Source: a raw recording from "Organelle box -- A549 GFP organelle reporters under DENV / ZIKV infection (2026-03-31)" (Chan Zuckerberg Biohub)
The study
Live A549 human lung adenocarcinoma cells, each well carrying one GFP-tagged organelle marker, were imaged in 3D every 6 h on a spinning-disk confocal, in two uninfected wells, a Dengue-virus well and a Zika-virus well. The collection pairs organelle reporters with label-free phase across these conditions.

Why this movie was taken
It is one of nine fields from the Zika well (D5) with this marker, not chosen for what it shows; fields of one well may overlap and are not independent replicates. Left panel: GFP-tagged CLTA, a marker for clathrin-coated vesicles, as the archive's maximum projection, which may not span the full cell depth (gamma 0.7; brightest parts can saturate). Right panel: the same field in label-free phase, reconstructed from brightfield, one plane. Scale 0.352 µm per pixel. Four frames, at 0, 6, 12 and 18 h after the first; filming began a few hours after virus was added, dose not given. No channel reports which cells are infected. Cells can move, divide or detach unseen between frames. Contrast is fixed; bleaching, drift and focus are uncorrected.

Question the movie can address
Do the distribution or brightness of the CLTA signal, or the cells' shape, number and attachment, change over 18 h in the Zika well, and does any change differ from that in uninfected wells?

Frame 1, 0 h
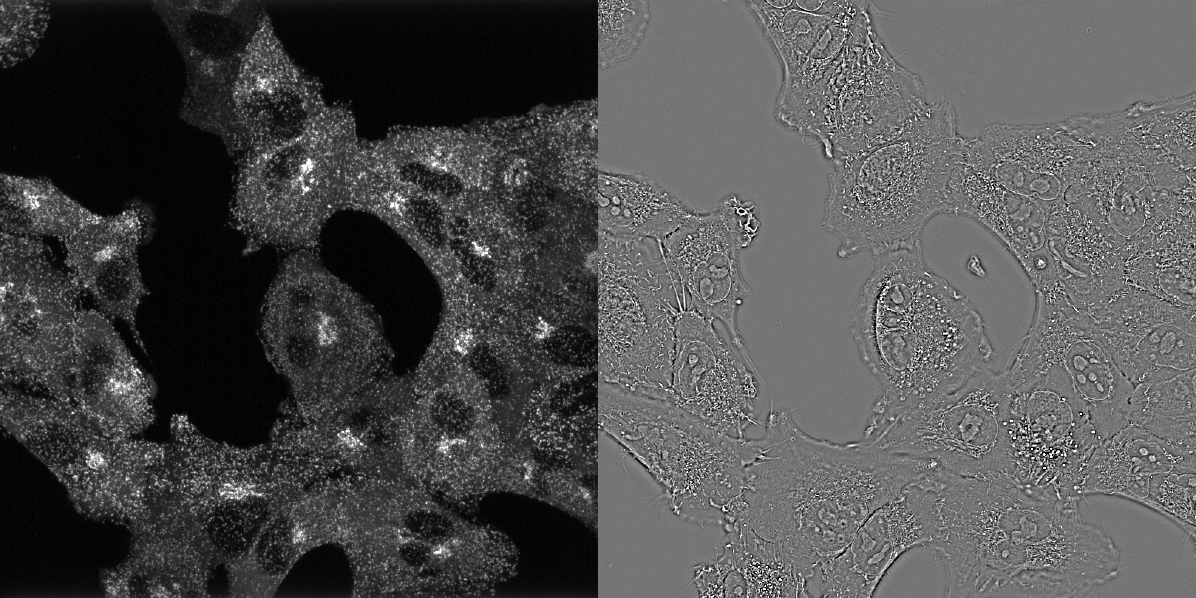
Clathrin in these A549 cells is working at two main sites. Clathrin triskelia, each three heavy chains with light chains such as CLTA, assemble into coats that bend membrane and gather cargo. The many fine CLTA puncta across each cell, out to its margins, are probably coated pits and vesicles at or near the plasma membrane. The brighter cluster beside most nuclei fits coats on the trans-Golgi network and nearby endosomes, though a projection stacks these layers and no Golgi marker confirms it. Unassembled CLTA probably supplies the cytosolic haze, which nuclei exclude; the puncta lying over nuclei are probably coats on the membrane above or below. One cell at the upper edge is much dimmer than its neighbour, probably from lower reporter expression.

In other work, Zika entry uses clathrin-mediated endocytosis, with caveolae also contributing in glioblastoma cells [PMC7069030]; the virus then replicates on remodelled ER and leaves through the secretory pathway. Filming starts hours after virus addition, so much of the first entry may be over; the experiment instead asks whether infection later alters clathrin traffic, shape or adhesion.

For now the cells look healthy: flat, attached in connected islands around open gaps, with clear nuclei and nucleoli in phase. The central cell, rich in coarse granules, holds two or three nuclei or nuclear lobes in a row, perhaps after failed cytokinesis. Three uninfected fields begin with the same two-site layout, though with more open space (cells cover 29 to 48% of the field, against 62% here). Nothing yet identifies infection.

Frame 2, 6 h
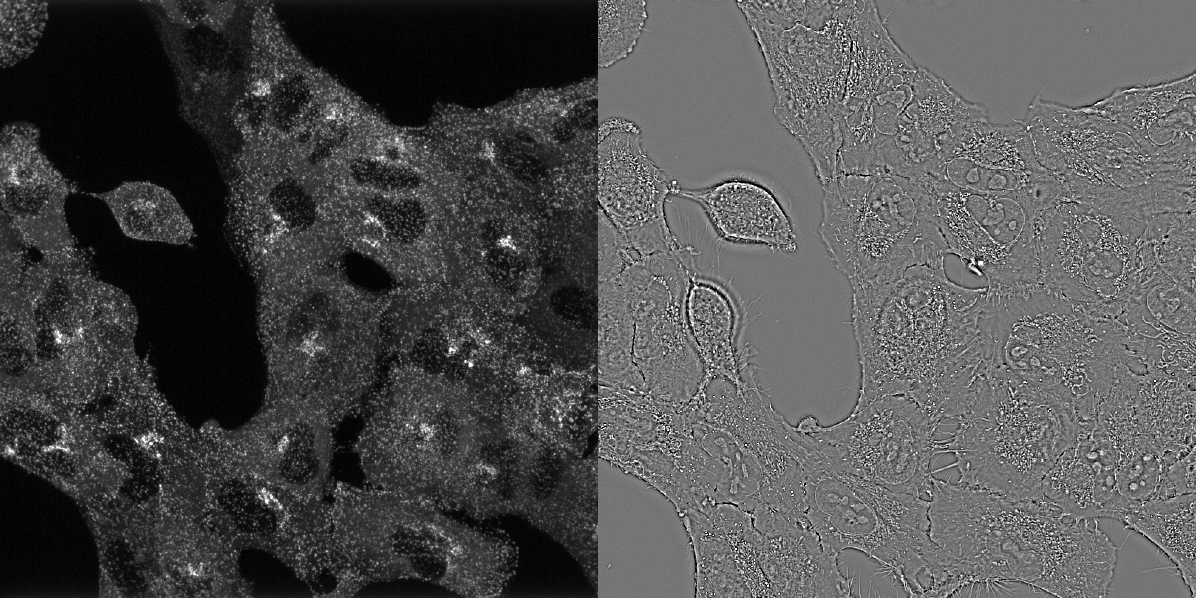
The A549 sheet is closing up: cells right of the open lane have spread and joined, so the once nearly isolated central cell now lies flush with its neighbours and the oval gap beside it has shrunk from about 1,300 to 150 µm². Cells cover about 70% of the field, up from 62%. Actin-driven protrusion and new cell-cell contacts probably did this, so most cells still adhere and move well.

Two cells on the lane's left side are compact and thick, with strong phase rims. One is a spindle tethered by a thin tail, its CLTA puncta and weak central cluster still present. They could be migrating, re-spreading after division or partly retracting; 6 h sampling cannot separate these, and neither shape identifies infection. A similar tethered, rounded cell appears in an uninfected field.

Clathrin keeps its two-site layout, with puncta as dense as before, but the juxtanuclear clusters have weakened. The share of cell area far brighter than the typical cytoplasm fell from 1.7 to about 1.0%, while that typical level dropped only 8%, so uniform bleaching does not explain it. Less trans-Golgi clathrin, or clusters flattened by spreading, could. The same measure fell less in three uninfected fields (about 1.8–2.1 to 1.5%), but another Zika field hardly changed, so the loss cannot yet be credited to Zika.

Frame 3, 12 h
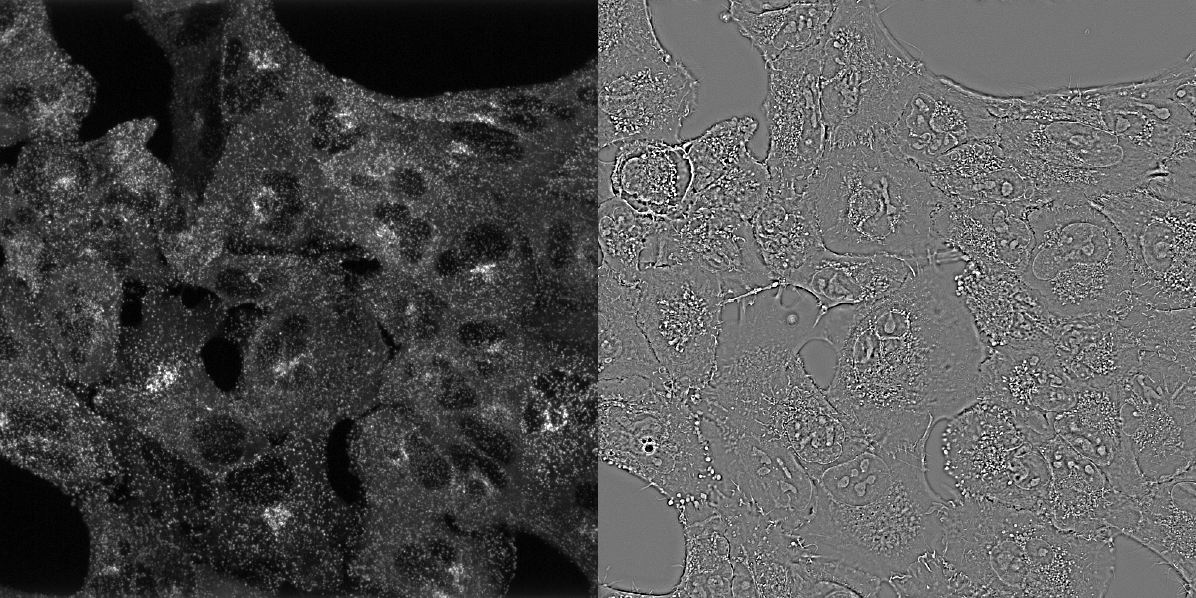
The A549 cells have closed most of the open lane, leaving about 1,400 of its 6,700 µm² as a gap at its top, plus a few small holes. Cells from both sides probably pushed out actin-driven lamellae and joined. Two now spread very thinly across the former lane, nearly smooth in phase around a granular centre; the central one still shows at least two nuclei. The tethered spindle cell can no longer be picked out; it probably re-spread or merged into the sheet, but detachment is possible.

Clathrin follows this flattening. The thin lamellae show fainter CLTA haze and sparser puncta, as expected if the same cytosol and coats cover more area, with no need for lost clathrin. Both cells keep a juxtanuclear cluster, one very bright, and across the field the bright-cluster share is only slightly lower than at 6 h, so the trans-Golgi pool persists at its reduced level. Near the right edge, where coarse CLTA spots were already present at 0 and 6 h, a cluster now forms an arc beside a nucleus.

The cytoplasm is becoming coarser in phase, most clearly in the upper-left group: about 47% of cell interior is now coarsely granular, against 37% at 6 h. Three uninfected fields show no such rise. One cell in that group has rounded up behind a strong phase rim; its intact central cluster argues against mitosis, when Golgi clusters usually disperse. Beaded granules line some borders, as they also do on uninfected cells. Crowding, retraction or early stress could explain these, and no cell is identified as infected.

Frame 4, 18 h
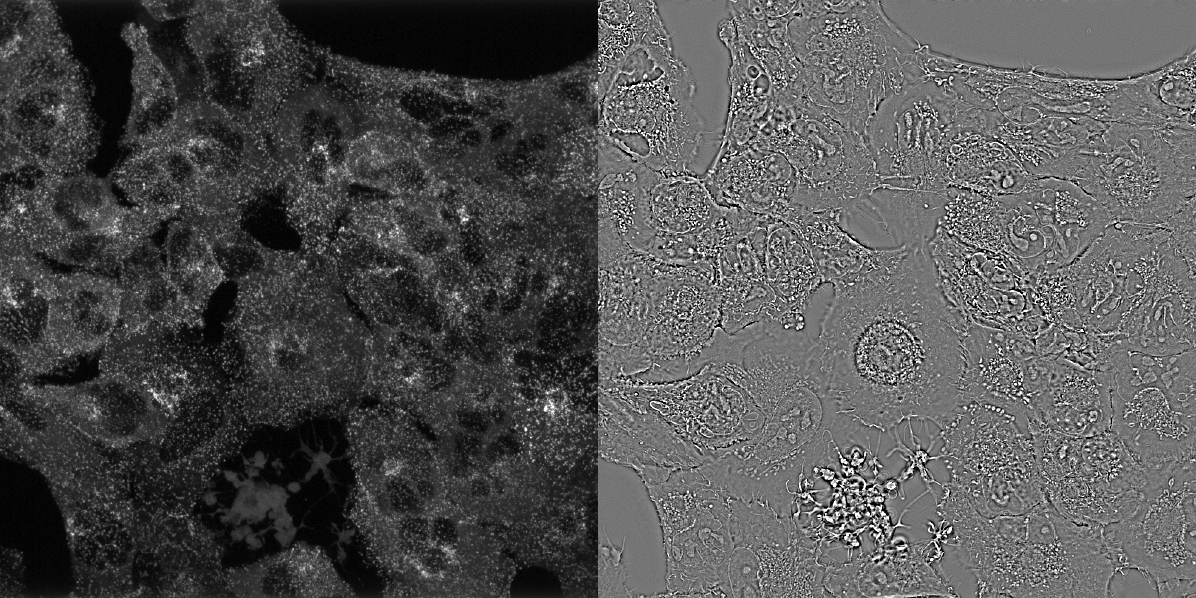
At least one A549 cell has broken up, probably by apoptosis. Where flat, attached cells lay below the former lane at 12 h, there is now a cluster of blebs and beaded, spiky processes in a cleared space. The spikes may be apoptotic protrusions or retraction fibres. CLTA fills the fragments smoothly at about normal cytoplasmic brightness, with few puncta, as expected if coats have disassembled. Six-hour sampling misses the onset, and the remains could have drifted in. Dark-rimmed fragments also lie in two other Zika fields by 18 h but in none of three uninfected fields. In other work, A549 cells given a high Zika dose begin rounding at around 24 h [PMC9431523], whereas low doses spared normal A549 cells for six days [PMC7349056]. Infection is thus a plausible cause, but this cell is not shown to be infected.

Neighbours remain attached and keep their puncta, yet the change extends beyond the dead cell. Coarse phase granularity now fills about 59% of the surviving cells' interior, up from 47%. Bright CLTA clusters have halved again, to about 0.4% of cell area, with the cytoplasmic level unchanged, so trans-Golgi clathrin has probably dispersed or shrunk in many cells. Some bright clusters survive, including one near the right edge.

The thin central cell has gathered its granules into a compact disc about 25 µm across with a dense rim, hiding its nuclei in phase. Its CLTA cluster has opened into a fainter, broken arc, perhaps through trans-Golgi dispersal or a focus change. In the upper-left group a round granular cell with a weaker rim and hazier CLTA lies near the former strongly rimmed one; whether it is the same cell is uncertain.

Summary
In these A549 cells, clathrin appears to serve two routes. Fine CLTA puncta fit coated pits and vesicles near the plasma membrane, and juxtanuclear clusters fit trans-Golgi and endosomal coats. Both are present in most cells at 0 h, when attached islands surround an open lane and cover 62% of the field. By 6 h the cells right of the lane have spread and joined, while two cells on its left are compact, one held by a thin tail; the clusters are already weaker. By 12 h most of the lane is closed, probably by actin-driven spreading, two very thin cells show fainter haze and sparser puncta, and the cytoplasm of other cells is turning granular in phase. At 18 h cells cover 85% of the field and most remain attached with puncta, but granularity is widespread and bright clusters are scarce. Below the former lane, one or more cells have become blebs and beaded processes filled with smooth CLTA, probably through apoptosis.

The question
Largely, within limits. Shape and attachment change: cells spread and join at 6 and 12 h, and fragments lie in a cleared patch at 18 h. CLTA distribution changes too. The share of cell area occupied by clusters far brighter than the typical cytoplasm falls from 1.7 to 0.4% here, and from about 1.9 to 0.3–0.6% in two other Zika fields, but only from about 1.8–2.1 to 1.1–1.3% in three uninfected fields. Coarse phase granularity rises from about 35 to 59% of cell interior here, and similarly in the other Zika fields, while it falls slightly in the uninfected ones. Fragmented cells appear in all three Zika fields and none of the uninfected ones. By contrast, spreading occurs in both, and the typical CLTA level drops similarly (13% here, 8–21% uninfected), as does punctum contrast, so these shifts need not be viral; bleaching may contribute. The differences fit infection, but one Zika well and two uninfected wells cannot separate virus from well effects, and Zika fields began more crowded. Infected cells are unidentified, and cell number is unresolved because division, migration and loss cannot be separated.

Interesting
1. Juxtanuclear clathrin clusters fade relative to the surrounding cytoplasm, more in Zika fields than in uninfected ones. Infection may disperse the trans-Golgi: in other work, Golgi structures were barely visible in Zika-infected glioblastoma cells [PMC8435300]. Crowding or cell thickness could contribute. I am fairly confident of the difference, not of the cause. TGN46 and EEA1 in 3D, with a Zika envelope or double-stranded RNA stain, would test it.

2. Granules in the thin central cell, which has two or three nuclei or nuclear lobes earlier, gather into a disc about 25 µm across at 18 h as its CLTA cluster opens into a faint arc. Perinuclear organelle clustering by Zika or stress could explain this; its flatness argues against full mitosis. The disc is clear, its cause very uncertain. An infection stain plus Golgi, lysosome and lipid-droplet markers would help.

3. The dying cell's fragments hold smooth CLTA with few puncta, perhaps because coats disassemble or endocytosis stops. I am confident of the pattern, less of apoptosis, and not of the mechanism. A caspase reporter, transferrin uptake and imaging every few minutes could test this, with an infection stain to assess the virus's role.

